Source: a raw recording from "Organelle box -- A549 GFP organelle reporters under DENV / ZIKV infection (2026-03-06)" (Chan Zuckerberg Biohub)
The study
Live A549 human lung adenocarcinoma cells, each well carrying one GFP-tagged organelle marker (MAP4, TOMM70, VPS35, ATG101, ATP1B3 or PEX3), were imaged in 3D every 6 h by spinning-disk confocal, in two uninfected wells, a Dengue-infected well and a Zika-infected well.

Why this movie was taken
It is one of 9 Dengue fields (well C2) with the TOMM70 marker, part of a systematic collection; nobody chose it for what it shows. Zika (D2) and uninfected (A2, B2) fields share its layout and fixed contrast. Left: TOMM70-GFP (mitochondrial outer membrane), maximum projection that may not span the cells' whole depth, reduced in size, gamma 0.7; the brightest parts can saturate. Right: label-free phase, one plane, reconstructed from brightfield. 0.353 µm per pixel. Four frames, at 0, 6, 12 and 18 h after the first; filming began a few hours after virus was added, dose not given. No channel reports which cells are infected. Cells can move, divide or detach unseen between frames. Bleaching, drift and focus are uncorrected. Fields of one well may overlap and are not independent replicates.

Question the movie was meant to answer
Do the mitochondrial marker's distribution and the cells' appearance or number change over 18 h in the Dengue-infected well, and how does this compare with uninfected and Zika wells?

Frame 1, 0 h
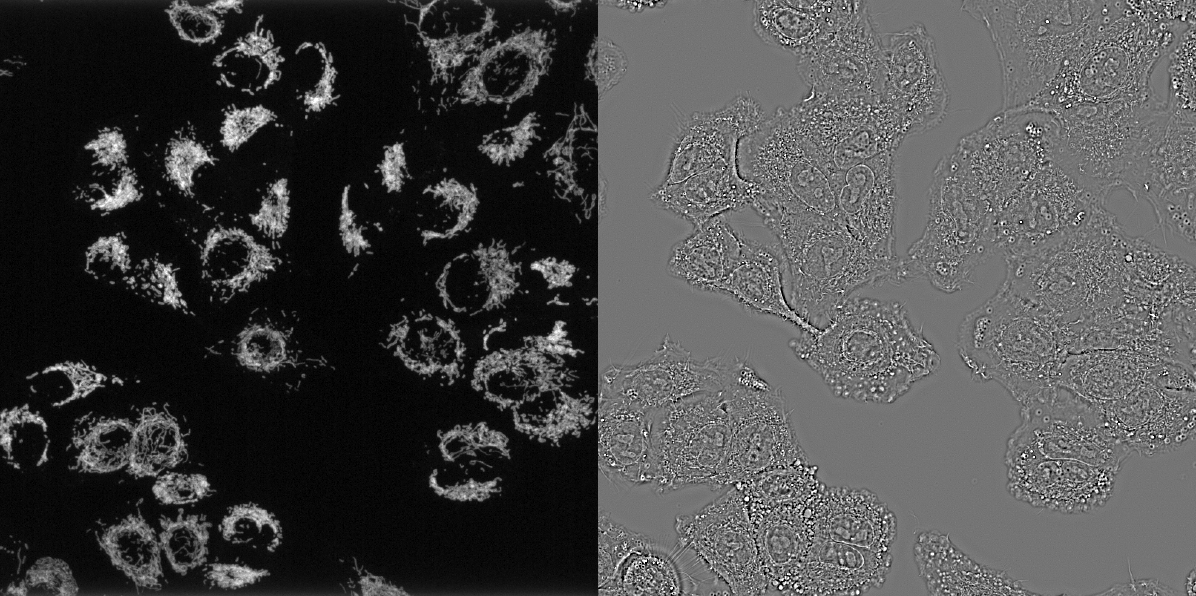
These A549 lung epithelial cells carry GFP on TOMM70, an outer-membrane receptor that takes chaperone-bound precursor proteins for import, so the signal outlines mitochondria but does not report their membrane potential or ATP output. Mitochondria are normally moved along microtubules and remodelled by fusion and DRP1-driven fission. Dengue replicates on ER-derived membranes that touch mitochondria. In other work its NS4B protein restrained DRP1 and favoured elongation [PMC6963221], whereas in A549 cells its protease cleaved mitofusins and favoured fragmentation [PMC4696832], so the network could shift either way; TOMM70 also relays MAVS antiviral signalling [PMC7583919].

At this point most cells look viable and adherent, spread in flat islands with thin margins, visible nuclei and many refractile granules, probably lipid droplets, other vesicles or small surface blebs. One cell at the lower-left corner has instead rounded up on retraction fibres, with dim mitochondria spread through its body, so it is probably entering or in mitosis. In the spread cells mitochondria gather around the nucleus, as rings in some and as dense one-sided caps in others, leaving much of the outer cytoplasm sparsely populated. Network shape already varies: many capped cells of the left island hold short rods, while the lone cell below them, touched only by a thin process from that island, sends a few threads outward and a neighbouring pair at lower left has filamentous networks. Such variety could reflect cell shape, crowding or cell cycle as easily as virus. Because virus was added hours earlier and no channel marks infection, this is an early reference, not an uninfected baseline.

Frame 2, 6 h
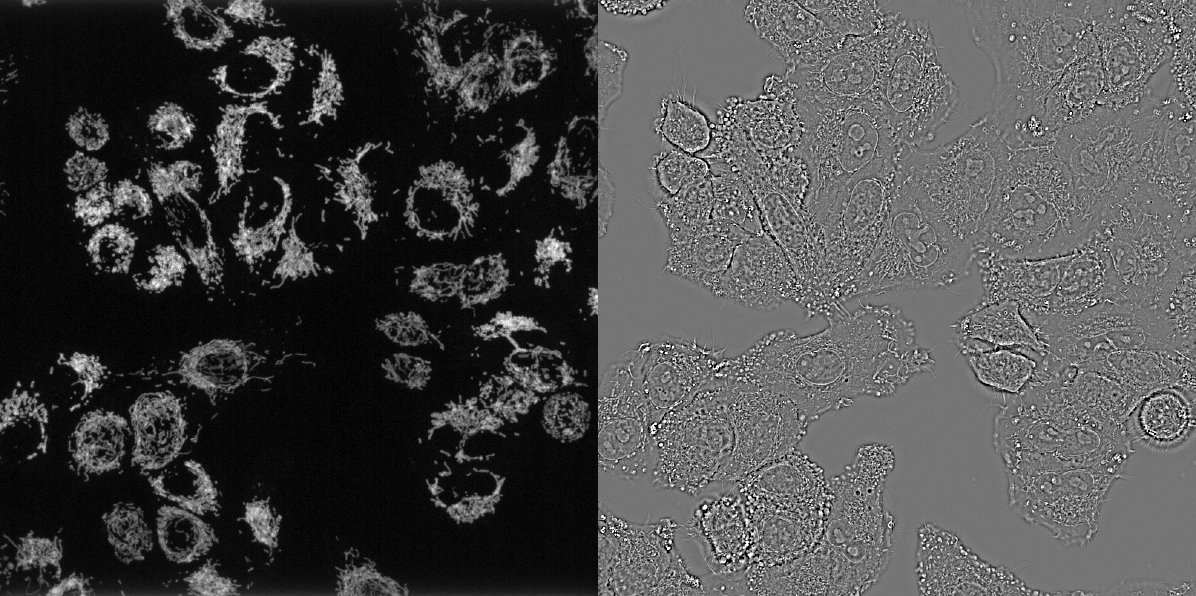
The cells are still migrating and apparently proliferating, with no obvious widespread loss. The gap between the upper islands has mostly closed, and the formerly lone cell has stretched to meet the lower-left island. Most of its mitochondria still ring the nucleus, but sparse threads now run out along its long axis, probably on microtubules. Compact, thick-edged neighbours at the upper-left margin and in the right-centre gap look like recent daughter pairs, though division itself fell between frames. Their dimmer mitochondria fill small, rounded bodies, as expected when organelles have been dispersed for inheritance. A rounded cell at far right, with mitochondria spread throughout, is probably mitotic, but detachment or early death could look similar. In the lower-left island another cell has drawn in and is studded with refractile beads that bulge from its outline, more like surface blebs than internal droplets; its dim, evenly filled mitochondria resemble those of the dividing cells more than a collapsed network.

Mitochondrial shape differs between cells: several in the left island hold short, rounded pieces, much as that island already did, while others nearby have longer, branched networks. Fission before division, local stress or infection could each produce the fragments, so this mixture shows no uniform shift attributable to Dengue.

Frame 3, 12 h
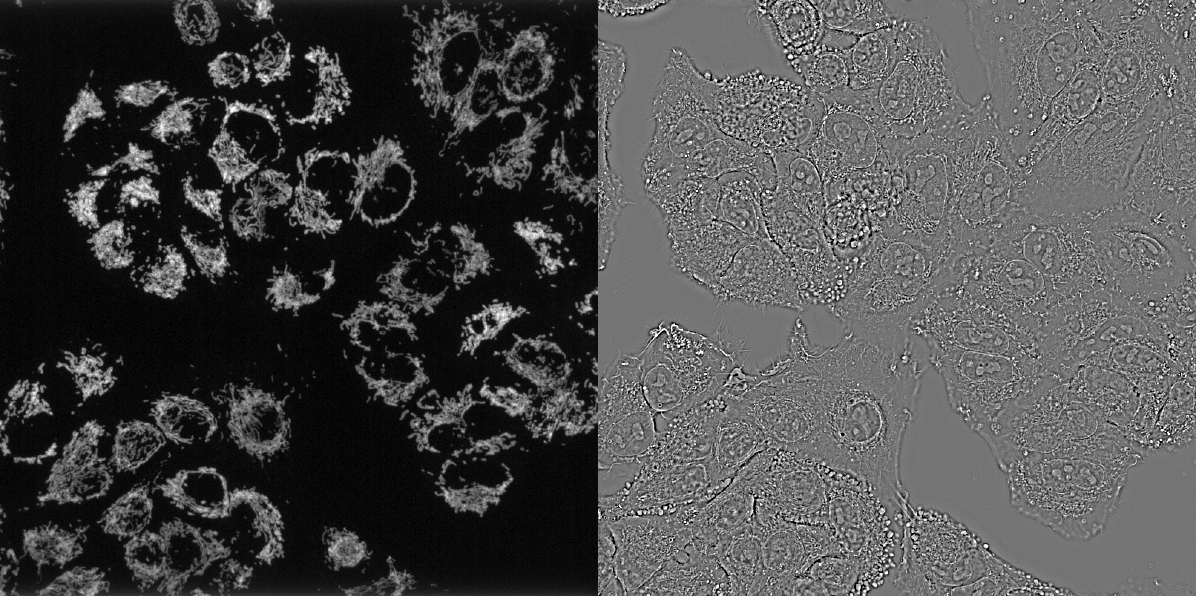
The cells keep migrating and spreading, and many appear to pass from a compact state, probably after division, back to flat growth. The two presumed daughter pairs support this: the cells in the right-centre gap have flattened into the neighbouring sheet, and their small, filled mitochondrial masses have opened into branched arcs around the nuclei. The upper-left pair has probably flattened too, with mitochondria now in one-sided caps, as expected when interphase microtubules re-form around a centrosome. At the upper edge a new pair with small nuclei has taken the place of one large cell, suggesting a further division, beside a cell that has rounded up on retraction fibres. The far-right rounded cell is no longer recognisable; it may have divided, but its fate fell between frames. The bead-studded compact cell of the lower-left island is also gone, its place filled by flat neighbours, so that appearance may be reversible.

Mitochondria remain mixed: dense caps of short rods persist in the left island, while threads surround nuclei in the lower island. Two places in the upper sheet are now crowded with refractile granules. One is a finely granular, domed patch at its upper margin; the other has larger spheres, perhaps blebs, lipid or vacuoles, over two dim mitochondrial masses that still hold long threads. Neither widespread fragmentation nor cell loss is evident, so Dengue remains an unproven cause of these differences.

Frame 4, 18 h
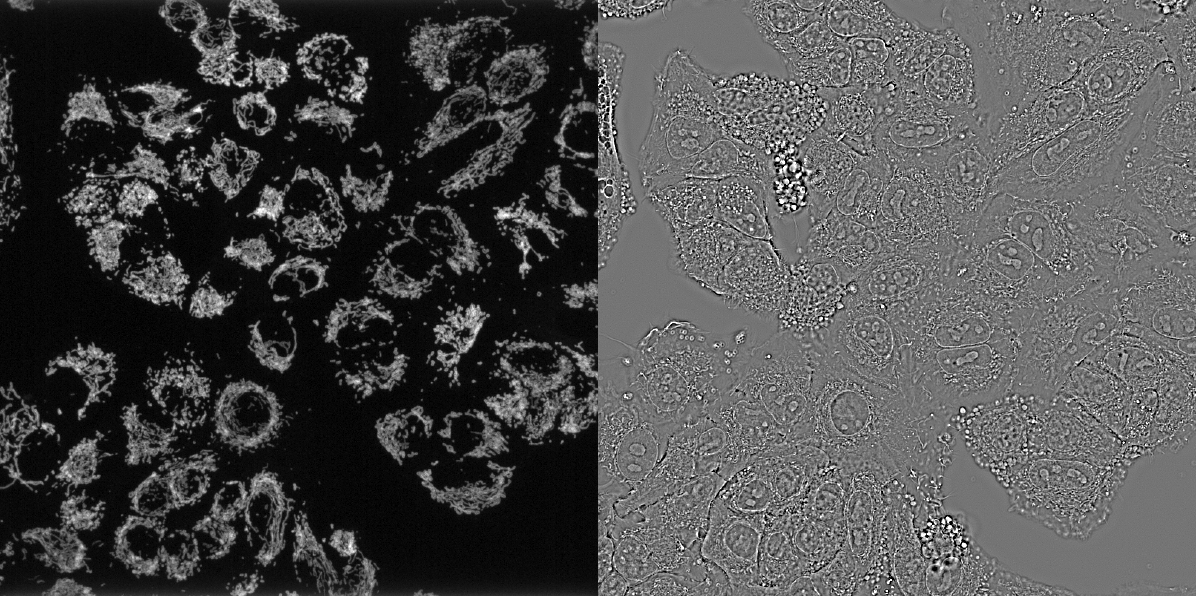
The sheet keeps expanding: cells have closed most of the space between the upper and lower-left islands, so growth and migration outweigh any visible loss. At the upper edge two spread neighbours now stand where a cell had rounded up, probably its daughters. At least two cells, however, now look badly stressed. Beside a small new opening in the upper-left island, spheres a few micrometres across are packed into a compact cluster with a knobbly outline, and the mitochondria in its upper part are separate round dots, consistent with excess fission or failed fusion; a flat cell at this spot at 12 h can no longer be recognised. At the lower sheet edge, where a spread cell lay, a second ring of spheres encloses a small, bright mitochondrial clump. Contraction with blebbing and collapsed mitochondria would fit early death, but vacuolation or lipid overload could look alike, and infection is unmarked. The place that held large spheres over thread-like mitochondria at 12 h now shows none, so those spheres have moved, regressed or been lost.

Elsewhere the networks are varied rather than shortened overall: pieces look shorter around the central paired nuclei, the left island keeps its short rods, stretched upper-right cells align long threads with their axis, and one lower cell encircles its nucleus with curved filaments. Short pieces make up about 9% of the resolved mitochondrial length, as they did at the start. The change is therefore confined to a few cells and does not by itself point to Dengue.

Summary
A549 cells keep spreading, migrating and apparently dividing as a sheet while their mitochondria, outlined by TOMM70-GFP, are rearranged by transport, fusion and fission. At 0 h the cells form separate islands, with mitochondria in perinuclear rings or one-sided caps, and one rounded cell is probably mitotic. By 6 h the upper islands have largely joined. Compact pairs, probably new daughters, contain small, dim, filled mitochondrial masses, and one stretched cell sends sparse threads along its axis, probably on microtubules. By 12 h those pairs have flattened and their networks have opened into arcs or caps, consistent with return to interphase. By 18 h cells cover about 86% of the field, up from 67%, and distinct mitochondrial masses have risen roughly from 44 to 67, so growth and migration outweigh visible loss. Cells studded with refractile beads, often bulging from the outline like blebs, come and go from 6 h. Two compact clusters stand out at 18 h: one beside an opening, with dot-like mitochondria, the other enclosing a collapsed clump. Short pieces and long networks coexist throughout, so mitochondrial form follows no single field-wide course.

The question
Within this field, mitochondrial distribution changes cell by cell: daughter networks open between 6 and 12 h, threads align in stretched cells, and two bead-covered cells at 18 h hold dots or a clump. There is no uniform fragmentation, elongation or cell loss: short pieces make up about 9–10% of mitochondrial length at every time. Comparison with a few other fields gives no sign of a Dengue-specific shift. Short-piece share was about 7–9% in three uninfected fields, 9–10% in one Zika field and 9–10% in a second Dengue field, with overlapping uncertainty. Coverage rose in all of them: from 47 to 74%, 46 to 63% and 62 to 86% in the uninfected fields, 49 to 63% with Zika and 50 to 64% in the second Dengue field. Rounding, compact pairs and bead-studded cells also occur without virus. Only the dense 18 h clusters were unmatched among the six fields, and two events in one field cannot be assigned to Dengue. Infection is unmarked, the first frame follows virus addition, one uninfected field lacks its 12 h image, and a few fields cannot exclude a small effect or one in a minority of infected cells. Brightness changes also cannot establish altered TOMM70 abundance.

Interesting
1. Neighbours in one sheet hold opposite network states at 18 h, dot-like in the upper-left cluster and long aligned threads at upper right. The difference is clear, its cause is not. Spreading, cell cycle, cell death or unequal infection could explain it. Dengue NS3 or dsRNA staining with a cell-cycle reporter, scored per cell in infected and uninfected wells, would separate these.

2. Two cells end as compact clusters of refractile spheres at 18 h, one beside a new gap. Contraction with dotted or clumped mitochondria makes early death plausible, though lipid storage or vacuolation remain possible. A 12 h place with similar spheres lost them by 18 h, so the state may not always progress. Imaging every 10–20 min with annexin V, lipid-droplet and LAMP1 probes would test this.

3. Refractile beads line free margins, notably in the lower island at 6–12 h and the lower-right cells at 18 h. Many protrude beyond the cell outline, so surface blebs are more likely there than internal droplets, and uninfected cells show the same, so virus is not required. Membrane and droplet dyes would confirm their nature, and a scratch assay without virus would test whether an edge alone suffices.

